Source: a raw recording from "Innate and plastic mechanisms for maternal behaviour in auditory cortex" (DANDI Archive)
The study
Mouse pups away from the nest emit ultrasonic distress calls, and virgin females can learn to retrieve them while co-housed with a mother and litter. The authors imaged calcium in excitatory or inhibitory auditory cortex neurons of female mice during pure tones, recorded pup calls and tempo-morphed calls, to ask what is innate and what depends on experience and oxytocin.

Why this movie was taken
It is one of many recordings across animals and sound sets, not chosen for what it shows, and may be uneventful. It shows the right auditory cortex in vivo of mouse EV86 (C57BL/6), a pup-experienced, co-housed virgin female. Two-photon imaging of a calcium indicator (type not recorded) in excitatory neurons; a cell brightens as calcium rises with firing. Prototypical calls (most common interval between syllables) and non-prototypical calls were played, but sound times are not stored, so brightening cannot be tied to a call. One grey panel, 59.14 s, 232 frames, about 3.9 per second, from raw frames 826-1059 of 1220. Running mean of 3 frames (0.8 s) and slight smoothing blur fast changes; fixed contrast, gamma 0.85, enlarged 1.5-fold. No correction for motion or bleaching; scale not recorded; view may be rotated or mirrored.

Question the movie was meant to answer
Which excitatory neurons, if any, change in calcium while pup calls of both kinds are played, and when?

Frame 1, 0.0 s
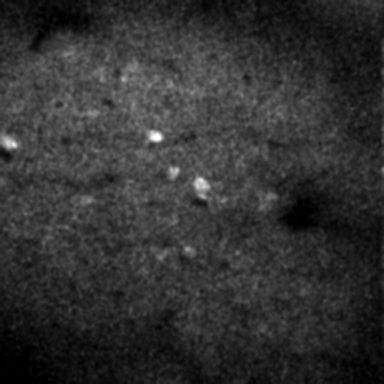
Excitatory neurons of the auditory cortex, lying among their own interwoven dendrites and axons, are mostly quiet or only faintly loaded with calcium in this first frame. Sound reaches such cells through the thalamus and through their neighbours, while local inhibitory neurons limit how many fire. Each burst of spikes opens voltage-gated calcium channels, and the indicator brightens quickly, then fades over a second or so as pumps clear the calcium. In this co-housed virgin, the experiment asks which cells respond to pup calls with the usual or an altered rhythm, a tuning that experience with pups may broaden or sharpen.

Only a handful of compact cell bodies stand out: two very bright ones, a slightly dimmer one with a smaller neighbour, and a few faint ones. The rest of the tissue glows diffusely, as expected of neuropil, and the large dark patch is probably a blood vessel blocking or excluding fluorescence. A few small dark centres with faint rims may be resting somata whose nuclei exclude indicator. One frame cannot tell firing from high resting calcium or heavy indicator expression; the steadily filled look of the brightest cells could mean either. Rises and decays in the coming frames will decide.

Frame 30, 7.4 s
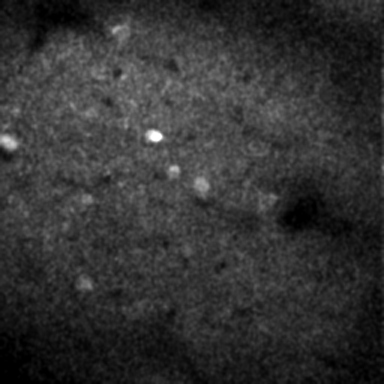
Two previously silent neurons now load calcium in repeated bursts. One, in the quiet tissue well below the central cluster, rises within about 0.7 s to a peak at 3.3 s, fades to a faint level by about 4.6 s and peaks again at 7.2 s, as two spike bursts separated by calcium clearance would look. The other, near the vessel-like shadow at the upper edge, first brightens at 5.1 to 5.6 s, dips by 6.1 s and is brightest at 7.2 s. Its first burst is its own, but its second coincides with the lower neuron's, which could reflect shared input, perhaps a sound, or chance. Firing is otherwise sparse and cell-specific.

The neuropil texture and most small dark gaps keep their pattern, and the tissue barely slides, so a change of focal plane is an unlikely cause of these events. The brightest central neuron also changes: it sags by about a third to 3.3 s, then climbs above its earlier level by 6.4 s, which looks like varying spike rate rather than fixed heavy expression. The edge cell stays steadily bright, so high resting calcium or heavy indicator remain possible there. The larger cell of the central pair and the faint cell below it wax and wane partly together, so slight depth jitter may contribute to those small changes.

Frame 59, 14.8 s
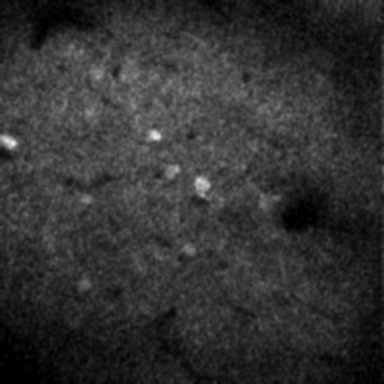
The clearest change is in the brightest central neuron, which stays loaded until about 13.3 s and then loses roughly 40% of its signal by 14.8 s, as calcium clearance after sustained firing would look. The edge cell stays bright, and the neuropil texture and dark gaps show no change of plane, so the soma is probably clearing calcium rather than slipping out of focus. This neuron is therefore active, not just heavily labelled.

The lower neuron fires on: after its 7.2 s peak it builds to further peaks near 10.4 and 12.5 s, each partly cleared before the next. The neuron near the upper vessel-like shadow fades to half by 8.4 s, then gives two weaker rises near 10.2 and 12.3 s, close to the lower neuron's, so the two may share some input.

A third neuron becomes active beside the larger paired neuron. A compact spot with a broader neighbour flares there at 8.7 to 9.0, 11.5 and most strongly 13.3 s, fading almost completely after the first flare and only partly between the later two. The repeated return of one shape at one place fits a cell and its dendrite filling with calcium in bursts. Without sound times, none of this can be assigned to a call.

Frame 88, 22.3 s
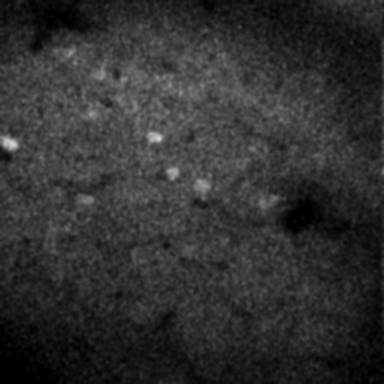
The brightest central neuron goes through a pause and a new spike burst. Its signal keeps falling from 14.8 s, with a small rise near 17.2 s, until it is a faint outline at 18.4 to 19.7 s; then it jumps about fourfold between 19.7 and 20.5 s, drops partly by 21.0 s and holds an intermediate level to 22.3 s. Pumps clearing calcium over several seconds, followed by a burst and weaker continued firing, would produce this sequence, and it argues strongly against a permanently loaded cell.

The tissue supports a calcium cause. Its texture and main dark gaps stay the same and it hardly slides, so no depth change accompanies the jump. A large depth change should also have altered the smaller paired neuron and the edge cell, which persist at steady brightness.

The larger neuron of the central pair dims by about a third after 20 s, and the lower-tissue neuron declines gradually after its earlier bursts, as slow clearance would look. At 17.4 s the larger neuron shows a dim centre, probably its indicator-poor nucleus. The central neuron's burst is good evidence of firing, but whether a call triggered it is unknown.

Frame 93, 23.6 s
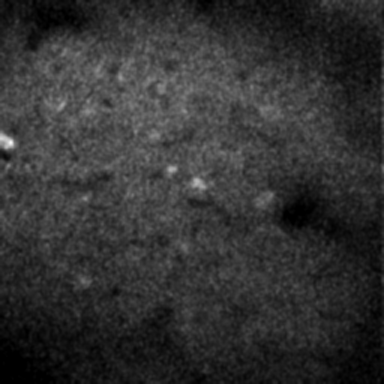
The brain starts to move, just as the brightest central neuron is losing its calcium. The tissue slides sideways from about 22.6 s, fine fibre-like texture emerges in the upper neuropil and the dark gap beneath the larger paired neuron lengthens, so the optical section is probably cutting the cells at a new depth. That gap is probably a small vessel or other unlabelled space, which calcium alone would not lengthen.

The central neuron fades over about 1.3 s until it barely stands out. Its fall continues a decline that began after the 20.5 s burst, while the tissue was still, so pump-driven clearance explains the start; the faster loss after 22.6 s may be partly the soma leaving focus. The earlier pause and burst stand, because they came before this movement.

The larger paired neuron becomes slightly brighter and more compact, its smaller partner shrinks and the faint cell to their left dwindles. The lower-tissue neuron brightens from 22.8 s to a peak near 23.0 s and is still visible at 23.6 s, which could be another short burst or the changing section. From here, changes in single cells need more caution, and no call response can be claimed.

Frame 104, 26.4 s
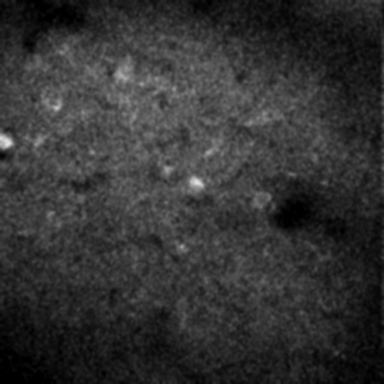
A neuron in the upper tissue, on the same side as the edge cell, now gives a transient-like signal. It goes from a faint crescent to a bright, partly filled soma by 24.6 s, stays bright to about 25.3 s, then fades to a dim rim by 26.4 s. A spike burst followed by calcium clearance would produce that fast rise and slower fall. However, the rise falls within the tissue's sideways slide and its outline also changes, from crescent to fuller body and back, so a shift in depth could contribute.

Depth movement is clearly still acting elsewhere. A ring-shaped cell, probably indicator-filled cytoplasm around an excluded nucleus, appears below it at 24.1 s and weakens by 25.1 s. The lower-tissue neuron is gone by 24.1 s, and an upper speck broadens into a tapered, pyramidal-looking soma that persists. The larger paired neuron dims to 24.6 s, then recovers by 26.4 s as the gap beneath it changes. The upper neuron is a candidate for firing, but it cannot be tied to a call.

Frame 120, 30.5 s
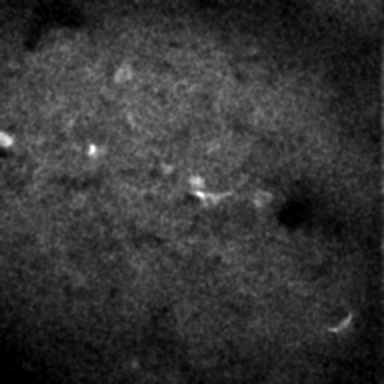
Several separate structures brighten almost together, most likely because their cells fire. Between 29.7 and 30.5 s a compact spot between the edge cell and the central pair becomes very bright, and a branched body lights up beneath the larger paired neuron. A thin curved structure in the far lower tissue starts earlier, near 29 s, and strengthens over the same second. Shared input, even a sound, could drive such a cluster.

The branched body lies where the compact flares of 8.7, 11.5 and 13.3 s occurred in still tissue. A quiet neuron with little indicator signal can look like part of a dark gap and then show its soma and dendrites when calcium enters, so filling of that gap does not require a new depth. The surrounding texture shows no abrupt change, unlike near 24 s. The tissue does slide by a small amount, and the larger paired neuron and the pyramidal-looking upper soma dim, so minor depth change may add to the effect.

Before that, the upper candidate neuron fades into the neuropil by about 27 s, compatible with calcium clearance, while the lower-tissue neuron returns weakly as a triangular soma near 29 s. The cell beside the vessel persists without a clear transient. Decay of the newly bright structures would strengthen the firing reading.

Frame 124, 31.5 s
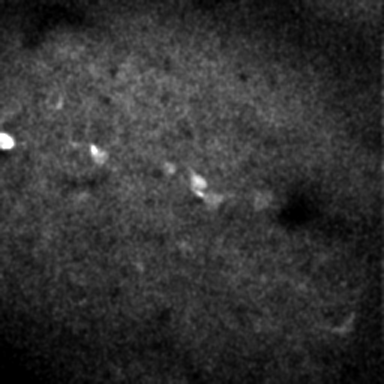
The edge cell joins the cluster of active neurons. It jumps by about half between 31.0 and 31.5 s, from an already bright level to the limit of the display range, as a strong burst adding calcium to a high resting signal would. It rises about a second after the compact spot and the branched neuron, so activity may be spreading through connected cells or following separate inputs.

The compact spot holds its peak while a dimmer, rounded body emerges beside it from 31.0 s. In another recording of this field the same cap and body brighten together, so they are probably one neuron, with its soma filling beside a brighter cap or process. Beneath the larger paired neuron, the branched neuron has passed its peak: its long arm fades and its body dims by about 40%, as clearance would look, while the larger neuron recovers. The far lower curved structure fades too.

A faint crescent appears in the upper tissue from 31.2 s, at the site of the earlier candidate neuron. The pyramidal-looking soma sinks into the neuropil and the tissue slides slightly, so some depth change continues. However, the texture does not jump, and these staggered rises and falls fit calcium better than one moving section.

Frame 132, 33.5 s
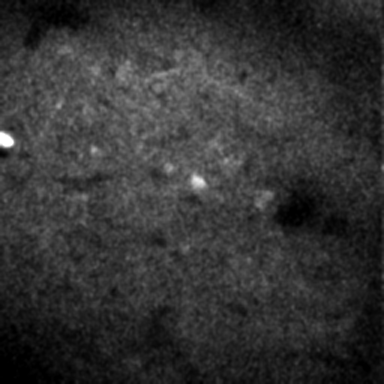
The cluster of active neurons is clearing its calcium, except for the edge cell. The compact spot and its rounded partner fall to about a third between 31.7 and 33.3 s, leaving a faint speck, and the branched neuron beneath the larger paired neuron thins by 32.3 s and is gone by 33.3 s. The dark gap it occupied returns, as it did after this cell's earlier flares. The far lower curved structure is lost by 32.3 s. Decays over one to two seconds are what pumps would produce after bursts, although the compact neuron drops fastest near 33 s, when a small loss of focus may add.

The upper candidate neuron's crescent peaks at 32.3 s and fades to a streak by 33.5 s, a small transient just after the others. The edge cell stays near the limit of the display range throughout, so it is probably still firing, or its calcium is still too high for a fall to show.

By 33.3 s a thin, straight process, probably a dendrite or axon, appears in the upper neuropil among faint ring-like outlines, so the section is not perfectly still. The larger paired neuron and the cell beside the vessel persist. The timing fits a brief, loosely shared bout of activity, but no sound can be assigned.

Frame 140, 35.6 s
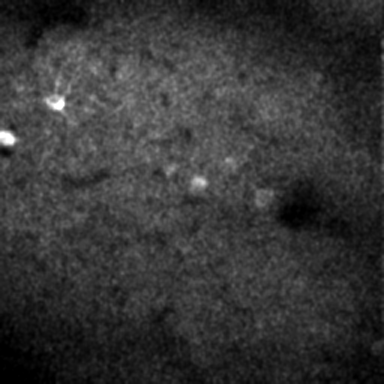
The upper candidate neuron now shows its strongest sign of firing so far. Its residual streak sinks into the neuropil by 34.8 s, then by 35.3 s it is a bright soma around a dimmer centre, probably the nucleus. By 35.6 s the soma fills further and thin processes, probably dendrites, stand out from both sides. A spike burst would do this: somatic calcium rises within half a second, while action potentials spreading back into the dendrites open calcium channels there too.

The surroundings support this, because the neuropil texture, the long dark gap and the vessel-like shadow change little as the neuron lights up. The edge cell starts to dim slowly, as its own clearance would look, and the last speck of the compact neuron is lost by 34.8 s. Depth still matters, though: the straight process in the upper neuropil is lost, the cell beside the vessel shifts between ring and filled outline, and the larger paired neuron dims slightly. A small shift could therefore have helped expose the dendrites. Whether a call triggered the burst is unknown; a smooth decay in place would strengthen the firing reading.

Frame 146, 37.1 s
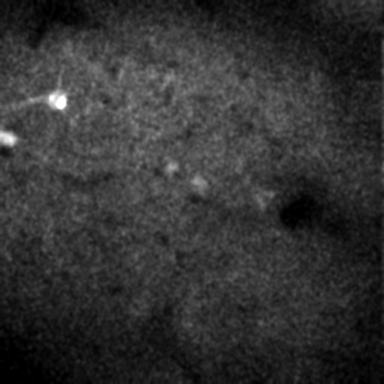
The upper candidate neuron holds its high calcium rather than clearing it. The soma stays intensely bright to 37.1 s, its dim centre filling in by 36.4 s, as continued or repeated spiking would produce. Lasting brightness is not proof of firing, though, and the smooth decay that would strengthen that reading has not come.

The dendrites show that depth is changing too. A long process, probably a dendrite, extends toward the edge of the view, faint at 35.8 s and progressively stronger to 37.1 s. Meanwhile the two upper processes reduce to one, and the short lower one fades. Backpropagating spikes would tend to load several branches together, so this exchange more likely reflects a slow drift of the optical section through the dendritic tree.

Other structures agree: the long dark gap blurs, the larger paired neuron dims while its smaller partner becomes clearer, and the cell beside the vessel narrows to a wedge. Firing with superimposed drift remains the best explanation for the upper neuron, but no call can be assigned.

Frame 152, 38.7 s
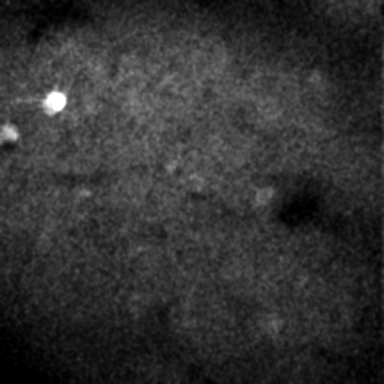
The upper candidate neuron gains still more signal, as continued spiking adding calcium faster than pumps remove it would produce. Its soma loses the last of its dim interior by about 37.9 s and stays near the top of the display range to 38.7 s, where the peak or a small decay could be hidden.

Its dendrites do not follow the soma. The long process strengthens near the cell body to 37.6 s, shortens at 37.9 s, is almost lost by 38.1 to 38.4 s, then returns as a thin, straighter line. A dimmer lobe, either part of this soma or an adjoining cell, emerges at 38.1 s. Depth movement explains this exchange better than calcium alone, and may also bring a brighter part of the soma into the section.

Elsewhere, the larger paired neuron fades to a faint outline, the cell beside the vessel becomes rounder and ring-like, and the edge cell changes shape. Three seconds of brightness without decay makes a single brief burst unlikely; sustained firing, or a heavily loaded cell moving into focus, remain possible.

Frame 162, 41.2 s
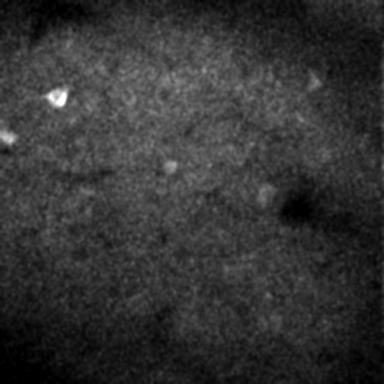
The upper candidate neuron holds its calcium to about 40.2 s and then begins to clear it, while movement in depth still reshapes its signal. Its soma dims sharply at 39.4 s and is bright again by 39.7 to 39.9 s. Loss and recovery that brief are too fast for calcium clearance, and the dendrite vanishes with the soma, so this is a momentary shift of the section rather than a pause and a new burst. From 40.2 s the decline is steadier: by 41.2 s the soma is a bright, angular rim around a dim centre, probably the indicator-poor nucleus, and has lost about a fifth of its signal.

The dendrite confirms the depth change: its long process returns at 39.9 s, leaves the soma at a new angle by 40.5 to 40.7 s, and is a short stub at 41.2 s. Calcium cannot redirect a branch.

Elsewhere, the smaller partner of the central pair gradually becomes a clear round soma, while the larger one and the dark gap beneath it disappear. The pyramidal-looking upper soma regains its tapered outline. This exchange again favours drift, so the neuron's loss is not yet the clean in-place decay that would confirm firing.

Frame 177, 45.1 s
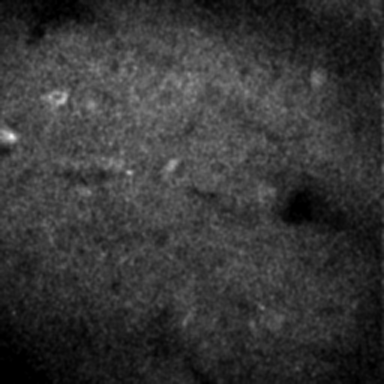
The upper candidate neuron now appears to clear its calcium, giving the closest thing yet to the in-place decay I was waiting for. Its soma is still intense at 42.0 s, narrows to a rim around its dim, probably nuclear centre by 42.5 to 43.0 s, then fades to a weak ring by 45.1 s. Because the ring stays in place with its nucleus still visible, the soma is probably being cut near its middle while pumps and buffers bring cytoplasmic calcium down. The roughly 3 s fall fits recovery after sustained firing better than after one brief burst.

The edge cell stays bright, so the loss is not global. This strengthens the firing reading for this neuron, but small depth shifts continue: its process shows at 42.5 to 43.0 s, nearly vanishes at 43.8 s, returns at 44.5 s and is mostly lost again. The small central soma also becomes elongated from 44.5 s, and a speck appears beside the long dark gap at 45.1 s, so drift may have exaggerated the final dimming.

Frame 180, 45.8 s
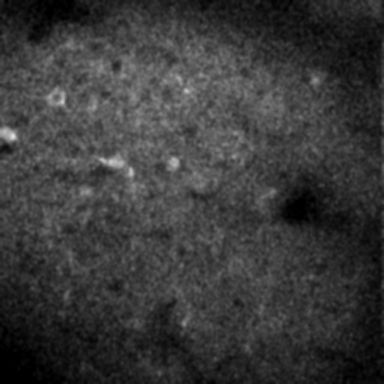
The tissue is probably shifting in depth again, bringing a tapered neuron-like body into the optical section. Between the edge cell and the central pair, a diffuse haze at 45.1 s sharpens by 45.8 s into a bright soma with a pointed process, while the speck beside it lengthens into a short, process-like piece. They lie about one cell diameter from the compact neuron that lit up near 31 s, nearer the central pair, so this is probably a neighbouring cell rather than the same one returning. A spike burst could raise calcium this fast, and the neuropil as a whole is growing brighter, but the small central soma changes from elongated to round, and a small dark hole, perhaps a capillary or unlabelled cell, becomes distinct in the upper neuropil. Firing is therefore possible but unproven.

The upper candidate neuron stops fading and remains a dim, rounder ring around its probable nucleus. That fits calcium settling near baseline after clearance, although depth movement could be masking further decline.

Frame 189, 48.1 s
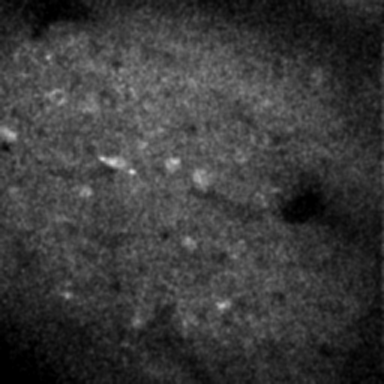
The optical section is most likely settling at a depth close to that of the first 22 s, so several somata reappear without needing to fire together. The larger neuron of the central pair grows from a haze at 46.1 s into a broad soma by 47.1 s, and the dark gap beneath it lengthens toward the vessel-like shadow by 47.6 s. Two lower-tissue somata emerge from about 46 s and persist. The nearer one was also present in the first 22 s; it is not the lower neuron that fired in bursts then. The farther soma was hardly visible at that depth, so calcium may add to its signal.

The neuropil itself brightens by roughly a tenth from about 45 s, peaking near 48 s. Widespread synaptic activity or arousal could do this by loading many fine processes, but a change of depth could too.

The tapered body thins into a spindle with bright tips by 47.1 to 47.6 s, then fills slightly, with no brief transient-like decay; this weakens the reading of a single short burst. Short fibre-like pieces, probably neurites, cross the lower tissue at 47.1 s and are nearly gone by 47.6 s. The upper candidate neuron's ring becomes fainter and broken, so continued calcium clearance there cannot be separated from focus loss.

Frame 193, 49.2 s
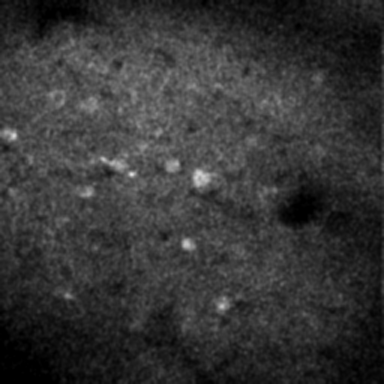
The larger neuron of the central pair, the lower-tissue neuron beneath it and the far lower soma gain signal together, which could be shared firing on top of a section that is still settling. The larger soma nearly doubles from 48.1 to 48.9 s, then levels off with a mottled interior, while the nearer lower one becomes compact and bright over the same second and the far one rises more modestly and rounds up. Spiking could raise calcium at this pace. The neuropil texture and the gap beside the larger soma change much less than they did just before, so calcium is a serious candidate, and a common input, perhaps a sound, is possible.

Depth change remains in play: the tapered body dims and separates into a thin process and a weak soma as a dark space opens beneath it, and fine fibre-like texture returns to the upper neuropil. The first two neurons also waxed and waned together in the first 22 s, which could mean shared input or similar sensitivity to small depth jitter. The upper candidate neuron's broken outline closes into a faint ring by 49.2 s, so focus loss probably contributed to its earlier fragmentation.

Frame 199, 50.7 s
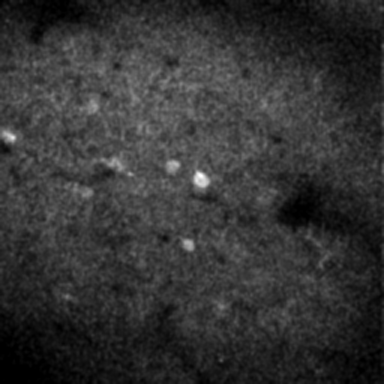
The larger neuron of the central pair gains more signal, perhaps from renewed spiking, but the optical section is probably still moving through its soma. Its broad, mottled body contracts into a compact, intense one by 49.9 s and stays bright to 50.7 s with no decay. Calcium entry could raise the brightness, but it would not remove the dim lobe at the soma's side or shorten the dark gap beneath it. The smaller partner and the lower-tissue neuron stay nearly steady, so the two neurons that rose together just before now part ways, which weakens any idea of joint firing.

The far lower soma fades steadily, the tapered body breaks into faint pieces, and the upper candidate neuron's ring is lost by about 50.2 s. Meanwhile thin branches, probably neurites, emerge below the vessel-like shadow from 50.2 s as that shadow spreads sideways. Depth change best explains this exchange, so the ring's loss cannot be credited to calcium clearance alone.

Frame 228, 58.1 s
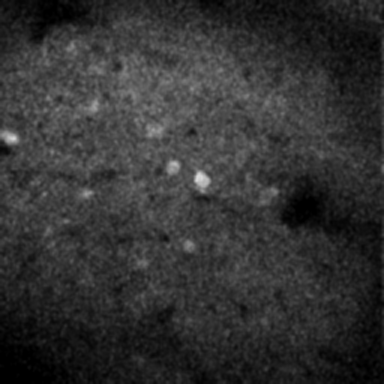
The central neuron that was brightest at the start fires again. It lies at the same place above the smaller central soma, where only indistinct neuropil shows at 53.3 s. A faint outline at 54.0 s becomes a bright cytoplasmic ring around a dim, probably nuclear centre by 54.3 s, the signal peaks at 54.8 s and falls to about a third by 55.8 s, leaving a weak soma and then a diffuse patch at 58.1 s. A spike burst would do this: calcium enters within half a second, then pumps and buffers clear most of it over about a second, leaving a slower tail.

The texture, both paired somata, the edge cell and the vessel-like shadow change little, so a depth jump is unlikely. The lower neuron that fired repeatedly early in the movie also responds: a dim soma with a process appears from 54.3 s, peaks near 55 s and is gone by 56.3 s. The two transients overlap, which suggests shared input, though chance remains possible.

The tapered body is gone by 53.3 s. The lower-tissue neuron beneath the larger soma nearly vanishes by 55.6 s and returns by 56.8 s, and the larger soma peaks near 52.2 s, dips to 55.8 s and partly recovers. Varying firing or small depth jitter could explain these. No call can be assigned.

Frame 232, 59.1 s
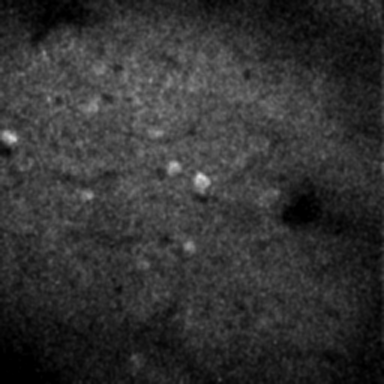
The central neuron that flashed near 54 s loses more of its remaining signal, with no new spike burst. Its diffuse patch holds to about 58.4 s, then flattens into a thin, faint bar by 58.9 to 59.1 s. The dimming is small and could be the slow tail of calcium clearance, but pumps would not reduce a soma to a sliver, so a slight shift of the section probably adds. In keeping with that, a faint round soma emerges beside a dark hole in the upper neuropil, a dim one appears in the far lower tissue, and a small dark hole near the central neuron loses contrast.

Both paired neurons, the edge cell and the lower-tissue neuron stay loaded without clear transients in this last second, favouring high resting signal or ongoing firing. Over the whole movie, firing is best supported in the central neuron at 20.5 and 54.8 s, in the lower neuron's repeated bursts between 3 and 13 s and again near 55 s, in the branched neuron's flares at 9 to 13 s, and in the upper candidate's 35 to 45 s episode. The cluster near 30 to 32 s, including the edge cell, is probably firing too. None can be linked to a call or its rhythm.

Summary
Sound reaches excitatory auditory cortex neurons through the thalamus and neighbouring cells, while inhibition keeps firing sparse. Spikes let calcium in within a fraction of a second, and pumps and buffers clear it over seconds. The tissue stayed at nearly one depth for the first 22 s, then slid and changed depth, most clearly near 23-25, 37-40 and 44-47 s, and settled again near its first depth for the last 9 s. Changes in the first and last stretches are therefore mostly calcium; those between need more caution.

In still tissue, the lower neuron fired in bursts near 3.3, 7.2, 10.4 and 12.5 s, a neuron at the upper edge near 5.6 and 7.2 s, and a branched neuron beside the central pair near 9, 11.5 and 13.3 s. The brightest central neuron cleared its calcium from 13.3 s, burst again at 20.5 s, and after a long quiet period flashed at 54.8 s, with the lower neuron close behind. The compact and branched neurons, the edge cell and the upper candidate lit up in turn at 30-32 s. The upper candidate was intense from 35.3 s into the early 40s.

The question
The movie answers this partly. At least six excitatory neurons probably changed in calcium: the central, lower, upper-edge and branched neurons with good confidence, because the tissue was still, and the upper candidate and the compact neuron with fair confidence. The edge cell probably added a burst at 31.2-31.5 s to its high resting signal. Most events were sparse, but three groups overlapped: the lower and upper-edge neurons at 7.2 s, the cluster at 30-32 s, and the central and lower neurons at 54-55 s. Such overlap is what a sound could cause, but so could spontaneous network activity, arousal or chance. The larger central neuron and the lower-tissue cells varied with both calcium and depth. Without sound times, no change can be assigned to prototypical calls, non-prototypical calls or spontaneous activity.

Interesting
1. The central neuron was loaded for 14 s, paused, burst, and was nearly invisible in similar tissue from 51 to 54 s before one brief flash. In two other recordings of this field it was also almost invisible for long periods and then bright. This suggests slow switching between active and quiet states. Fairly sure of the activity, unsure of the cause. Test: follow this cell through all 1,220 frames and align its active periods to sound blocks and to body movement.

2. The cells active at 30-32 s rose in sequence within about two seconds, and the branched neuron emerged from what looked like a dark gap. A shared input or local spread of activity could do this; slight movement at the same time may add to it. Moderately sure of firing, unsure of the cause. Test: fast volumetric imaging with a calcium-independent red label, asking whether the same group recurs with the same sound.

3. The edge cell often looks filled and stays bright, whereas the upper candidate shows a dim, probably nuclear centre. In other cortex, neurons with indicator in the nucleus respond abnormally (PMC9699699). However, the central neuron also looked filled at its brightest yet showed a dim nucleus at 54.3 s, so a filled look may only mean a very high signal or an off-centre cut. Low certainty. Test: depth stacks, nuclear staining and comparison of transient decay between the two groups.

